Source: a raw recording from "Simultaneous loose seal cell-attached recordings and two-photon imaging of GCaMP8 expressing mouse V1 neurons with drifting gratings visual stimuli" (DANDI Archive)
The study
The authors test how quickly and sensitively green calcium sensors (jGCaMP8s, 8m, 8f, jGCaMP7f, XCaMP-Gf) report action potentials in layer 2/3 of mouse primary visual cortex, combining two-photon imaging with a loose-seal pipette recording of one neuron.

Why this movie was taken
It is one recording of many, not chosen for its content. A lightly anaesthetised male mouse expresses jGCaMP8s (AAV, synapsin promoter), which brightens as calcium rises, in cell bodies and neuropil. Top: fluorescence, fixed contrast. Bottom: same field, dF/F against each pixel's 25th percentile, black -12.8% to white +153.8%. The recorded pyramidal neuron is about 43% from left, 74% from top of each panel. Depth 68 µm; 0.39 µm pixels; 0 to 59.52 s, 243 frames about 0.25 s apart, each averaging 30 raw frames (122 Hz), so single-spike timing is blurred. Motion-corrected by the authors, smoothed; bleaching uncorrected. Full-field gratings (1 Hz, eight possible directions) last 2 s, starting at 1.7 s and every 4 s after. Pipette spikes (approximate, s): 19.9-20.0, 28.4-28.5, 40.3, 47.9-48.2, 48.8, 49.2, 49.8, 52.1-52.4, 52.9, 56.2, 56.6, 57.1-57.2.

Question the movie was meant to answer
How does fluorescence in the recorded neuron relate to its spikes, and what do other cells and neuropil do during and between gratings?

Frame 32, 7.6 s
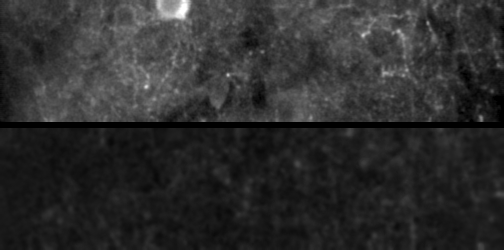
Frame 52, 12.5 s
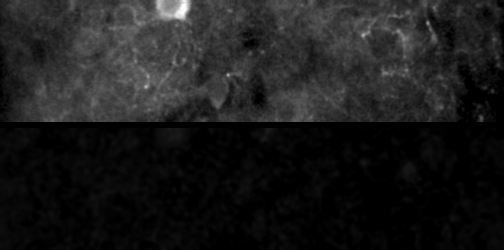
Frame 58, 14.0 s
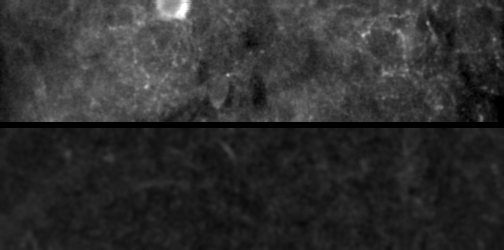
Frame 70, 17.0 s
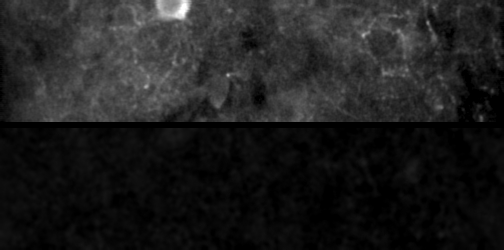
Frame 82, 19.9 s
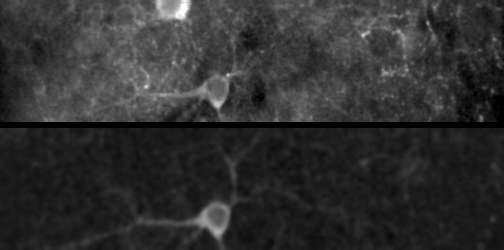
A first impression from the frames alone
Several processes repeatedly become active in the last second before a grating starts. The vertical process is raised at about 4.9-5.2, 9.1-9.6, 13.0-13.3, 24.8-25.6 and 29.3 s, mostly 0.1-0.9 s before an onset (5.7, 9.7, 13.7, 25.7, 29.7 s); it also shows faintly at 8.4 s. Oblique processes join at 9.1-9.6, 13.0-13.3 and 24.8-25.6 s, and others appear alone at 33.2 and 44.8 s. The notes call this spontaneous, but its place in the 4 s cycle looks non-random. It could be a late rebound 1.2-1.9 s after the last offset, a slow cortical rhythm entrained by the fixed 4 s period, or true anticipation. The exceptions (38.4 s, probably 46.0 s) and gaps in the cycle argue for caution.

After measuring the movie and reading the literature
Two thin branches light up only between gratings
In one recording from a lightly anaesthetised mouse, two thin nerve-cell branches lit up in 6 and 9 of 14 pauses between moving-stripe patterns, always starting about 0.7 to 1.6 seconds after the stripes vanished; the cause is untested, because the pauses never changed in length.

The decisive tests cannot be run here: no movie has varied, omitted or absent gratings, so rebound, entrained rhythm and anticipation cannot be separated by timing. What can be settled is whether the timing is real.

It is, for two processes in one movie. Brightened frames show a vertical process with a side bump, probably a spine, and an oblique segment above the recorded neuron. With local background removed, the oblique process O1 starts in 9 of 14 gaps, always 0.7-1.3 s after the grating ended; the vertical process V in 6 of 14, 0.7-1.6 s after. Every V gap is also an O1 gap, and a third segment follows V (r = 0.84), so "several" is too many. Onsets lead the next grating by 0.4-1.3 s, so not all are in the last second. The period scan peaks at 4.00-4.04 s; two blind scans pick out these same two sites as the late-gap ones.

Measurements against a wider claim: most activity is not in the gap (46% of 37 blind events). V falls silent after about 30 s. Other movies show nothing comparable: three of five have no late-gap patch, two have one small patch each, and a looser count does not separate this movie from the rest.

The account I favour, at about 55%, is delayed activation after offset. The pipette cell, recorded electrically, has 11 of 12 bursts in the gap, and the cell in rec_15972123 12 of 13, but three other pipette cells show no preference. Neuropil rises on average around process onsets and falls at the same phases in gaps without events, yet onsets do not follow the neuropil trough gap by gap and often precede it, so rebound from that dip is not supported. O1 followed all five gratings on the 135/315 axis and four of nine others (p = 0.09), so tuning remains open. Anticipation is unlikely, not excluded.

Averaging 30 raw frames blurs onsets by about 0.25 s but cannot create a 4 s rhythm; the signal is also in the fluorescence panel, survives neuropil regression, and is not explained by in-plane motion. Axial motion was tested only indirectly. The excerpt is about a third of the recording, and V's stopping warns that the rest may differ.

The paper's Methods give the 2 s grey and 2 s grating cycle; keyword searches found no gap activity, and figures could not be seen. The nearest paper opened, PMC4537103, reports late V1 reactivation after brief flashes in awake mice. What is left as new is a late response after long gratings in two processes: small, and of a known kind.

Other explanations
1. Slow spontaneous rhythm reset or entrained by the 4 s cycle, about 25%. For: light isoflurane, skipped gaps, V silent after about 30 s. Against: period scan peaks at 4.00-4.04 s. Needs a recording without gratings; not available.
2. True anticipation of the fixed interval, about 5%. For: before onset, fixed period. Against: anaesthetised, random directions, onset scattered 0.4-1.3 s before the grating, V fades rather than builds up. Needs jittered or omitted gratings; not available.
3. Chance among spontaneous events plus selection by the reader, about 7%. For: two processes sharing all V gaps, one movie, no movie-wide preference. Against: off-period folding, cycle-roll tests and two blind scans.
4. Classical OFF response or delayed tuned response to 135/315 gratings, about 5%. For: O1 5/5 on that axis. Against: delay of at least 0.7 s; O1 also follows 0, 45 and 225.
5. Display, averaging or motion artefact, about 3%. Against: see observation; V and O1 part at 32.5, 36.9 and 44.8 s. A small axial shift was tested only indirectly (image correlation with V 0.23, O1 0.16).

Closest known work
Nearest opened: PMC4537103 (passages): awake mouse V1 L2/3 cells show late depolarisation and spiking hundreds of ms after a brief grating flash, lasting about 2 s. Same: delayed post-stimulus V1 activity, similar delay. Differs: awake, 17-50 ms flashes, somata and Vm; the authors saw no evident late LFP with flashes over 200 ms. Left as new: a late response after 2 s gratings under light anaesthesia, in two dendrite-like processes of one movie.
PMC5758803 (opened, passages): echo responses in mouse A1 at the expected times after rhythmic tones at 2 s intervals, under isoflurane and awake. Same: interval locked, L2/3 calcium. Differs: auditory; seen after the train ended.
PMC5747522 (opened, passages): pigeon visual thalamus keeps an entrained light/dark rhythm; intervals below 10 s did not induce it.
PMC5519560 (opened, passages): V1 neuropil responses to gratings, highly correlated under light anaesthesia; nothing on offset timing in the passages returned.
PMC12369306 (abstract only): rebound after optogenetic activation of inhibitory cells in isoflurane-anaesthetised V1.
PMC3504086 (abstract only): sensory-evoked bursts in mouse visual cortex under isoflurane.

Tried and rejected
Movie-wide gap preference: not found. Recurrence elsewhere: not above other cycle windows. Locking to the neuropil trough: none. Link to preceding response size: none clear. Link to grating direction: undecided, p = 0.09 and 0.58. Motion, duplicate frames, changed structure: rejected. L as an independent process: rejected. O3 no events, O2 one.

